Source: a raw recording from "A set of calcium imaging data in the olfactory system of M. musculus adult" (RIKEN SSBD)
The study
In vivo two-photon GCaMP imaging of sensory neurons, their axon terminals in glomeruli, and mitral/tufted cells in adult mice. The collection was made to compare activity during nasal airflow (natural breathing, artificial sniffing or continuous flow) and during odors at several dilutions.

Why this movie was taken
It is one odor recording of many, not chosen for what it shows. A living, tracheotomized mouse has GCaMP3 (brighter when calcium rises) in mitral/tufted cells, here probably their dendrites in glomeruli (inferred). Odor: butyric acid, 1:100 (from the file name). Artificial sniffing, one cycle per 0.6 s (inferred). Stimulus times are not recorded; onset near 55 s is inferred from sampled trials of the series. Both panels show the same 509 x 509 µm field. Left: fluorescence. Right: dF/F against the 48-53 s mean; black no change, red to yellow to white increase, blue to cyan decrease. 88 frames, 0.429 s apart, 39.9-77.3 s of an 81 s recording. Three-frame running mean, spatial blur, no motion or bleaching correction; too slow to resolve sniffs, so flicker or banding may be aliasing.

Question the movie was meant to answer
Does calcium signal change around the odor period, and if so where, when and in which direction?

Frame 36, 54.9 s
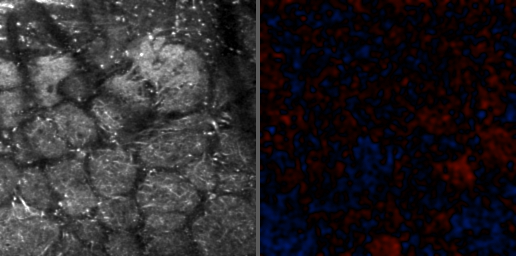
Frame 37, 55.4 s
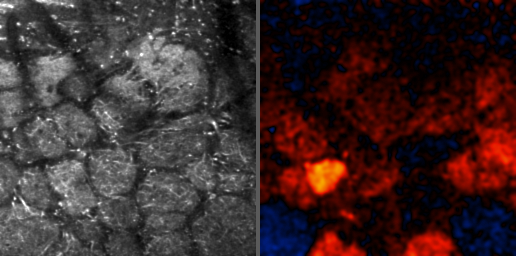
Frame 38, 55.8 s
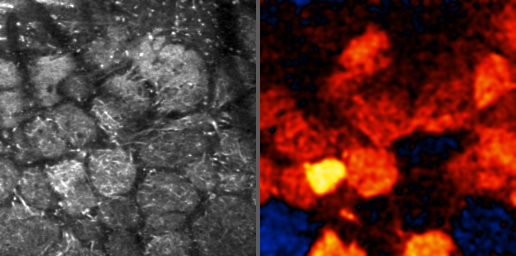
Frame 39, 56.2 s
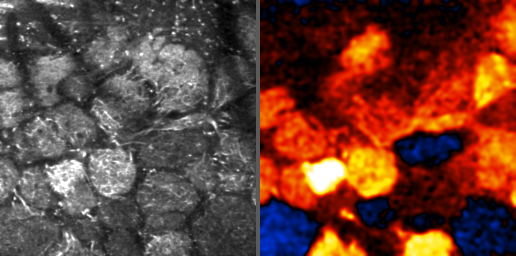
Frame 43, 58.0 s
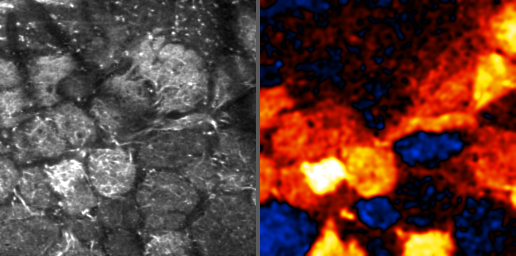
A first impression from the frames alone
One glomerulus fires at onset, falls silent, is recruited again over seconds, then bursts once more after probable odor offset. Seen: its tufts rise at 54.9-55.8 s, fall to near reference by 56.7-57.5 s, then climb from about 58 s to a plateau near 63 s, becoming one of the strongest responders. They dim at 67.4-68.3 s, brighten again to 69.1 s and lose most of the signal by 71.7 s. The adjoining lateral-edge glomerulus does the reverse during odor: it is strong at 56.2-56.7 s and fades as the triangle climbs, across a sharp shared border. Established: glutamate release onto these cells can facilitate over inhalations in some glomeruli, and periglomerular and short-axon cells can inhibit tufts. Inference: facilitating input, or inhibition gated by the lateral-edge neighbour that later lifts, would each give the second rise; the post-offset burst favours some release from inhibition. Three-frame averaging and sniff aliasing cannot produce a rise lasting about 5 s. My notes say repeat trials show the main reversals, but not whether this full sequence recurs.

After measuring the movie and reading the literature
One smell-map unit joins late, leaves late
During a roughly 12-second odor, one small unit of the mouse smell map responds little at first, then climbs over several seconds to become one of the most active, and switches off one to two seconds after its strongest neighbor, in all three recordings opened.

Not testable here: cause. These files hold no input imaging, no drugs, no other dilution and no stimulus log, so neither facilitation nor release from inhibition can be confirmed.

Mitral and tufted tufts in glomeruli are where smell input becomes bulb output. In this butyric acid trial most responding glomeruli peak within one or two seconds and then sag. A small triangular one does otherwise. In the main movie it reaches +29% at 55.4 s, drops to +6% at 57.1 s, climbs to about +118%, dips at 68.2 s, rebounds at 69.1 s and is nearly gone by 71.7 s. Drift is under 0.65 pixel and its fine structure is unchanged at plateau.

Across three movies the sequence splits. The slow climb and late switch-off appear in 3 of 3; half-fall comes 1.5-2.3 s after that of the strongest glomerulus. The onset burst, once neighbor light is removed, appears in 1 of 3. The rebound is clear in 1 of 3 and could be sniff aliasing. The silence returns to about baseline; that it goes below is not secure, since the corrected trace is equally negative just before the odor. The reliable result is 'late in, late out'.

An unbiased tiling of the field finds 21 of 441 tiles climbing slowly in all three movies, all in one patch: the triangle and the adjoining elongated glomerulus. The late fall belongs to the triangle alone. Slow calcium clearance could contribute to it.

Reciprocal gating by the lateral-edge neighbor fails in 3 of 3: unrelated glomeruli anticorrelate more, and after 60 s the neighbor rises with the triangle. Build-up of excitatory drive is the best inference, with waning inhibition a fair partner. The nearest paper opened, PMC8059884, already shows facilitating glomeruli and prolonged signals in glutamate input, tracked by calcium; PMC8578712 places much slow diversity in direct input. What is left as new is small: this combination in one glomerulus over a longer odor.

One lead is worth a test. In file order 4, 5, 6 the slow patch climbs earlier in 19 of 21 tiles, by 2.5 s in the median. Against it, early onsets also advance by 0.3 s, the early responders drift in amplitude, the tiles are two touching glomeruli, and there are three trials. It remains a lead.

The record gives no time course and the paper was not found, so it may already plot this. I rate it a new case of a known kind, mechanism open.

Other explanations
1) Early inhibition that wanes and unmasks excitation (about 30%, may coexist). For: dip below baseline in trial 4; the elongated neighbor is suppressed, then excited. Against: triangle dip small in trials 5-6 (lowest texture -0.09 and -0.04) and the elongated suppression nearly absent in trial 6, yet the climb is strongest there. Not tested by drugs.
2) Gating by the lateral-edge neighbor (under 5%). For: r = -0.57, -0.51, -0.27 over 56.2-66.5 s. Against: the unrelated round and strongest glomeruli anticorrelate more (-0.92 to -0.98), and after 60 s the lateral edge rises with the triangle (r = 0.86-0.94, part possibly bleed).
3) Slow odor build-up or washout, or a drifting delivery (about 10-15%). For: could make a sensitive glomerulus fall late. Against: 127 tiles respond promptly in 3/3.
4) Focus shift, motion, bleaching (under 3%): checks.
5) Slow calcium clearance rather than spiking for the late fall: not excluded. Triangle decay constant 1.7, 1.8, 1.3 s against 0.6-0.9 s in the lower lateral edge, but the triangle also holds a shoulder before it decays.
6) Sniff aliasing for the rebound: not excluded.

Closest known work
PMC8059884 (opened, passages), nearest. Same: glutamate onto mitral/tufted dendrites gives transient, adapting, suppressed and slow facilitating glomeruli, prolonged signals after offset, and biphasic responses in 3.5% of pairs; calcium follows glutamate. Differs: odor periods in the passages read were 2-4 s, not about 12 s; no burst-silence-climb sequence or trial-by-trial hastening seen there.
PMC8578712 (opened, passages). Same: slow diversity over inhalations persists when multisynaptic excitation is blocked. Differs: pharmacology, 4-8 s odors.
PMC3610170 (opened, passages). Same: M/T glomerular GCaMP; offset responses can follow sniff bursts. Differs: animals breathe for themselves.
PMC11908152 (opened, passages). Same: M/T glomeruli mixing excitation and suppression. Differs: concentration, not slow reversal.
PMC4585128, PMC3578271 (not opened, search openings only): habituation after 30 s odor; juxtaglomerular onset and offset cells.
Left as new after these: one glomerulus combining a multi-second climb with a late fall, and a possible trial-by-trial hastening.

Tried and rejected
Reciprocity with the lateral-edge glomerulus: rejected. Neighbor light as the whole of the trial 4 burst: rejected by texture projection, though the map match is weak (r = 0.26). A specific onset burst in trials 5-6: not found; the same measure does detect the known climb there. Late switch-off as a property of all slow tiles: rejected, it is confined to the triangle. Focus, drift, saturation: rejected (about 0.1% of pixels at display maximum). Could processing produce it? The three-frame mean and 2.3 Hz sampling cannot make a 5 s climb repeated in three movies, but they blur onset order by about 0.4-0.9 s and can make the rebound (a check gives swings near 20%). The texture projection uses a template from other trials, so it cannot create a signal from its own frames, but high-passing makes small negative values uncertain: texture reads -0.10 and -0.11 at 53.6-54.1 s before odor in trial 4, as large as the claimed dip, so 'below baseline' is not secure. Black clipping and gamma make dF/F values approximate. Unaveraged frames were not available.

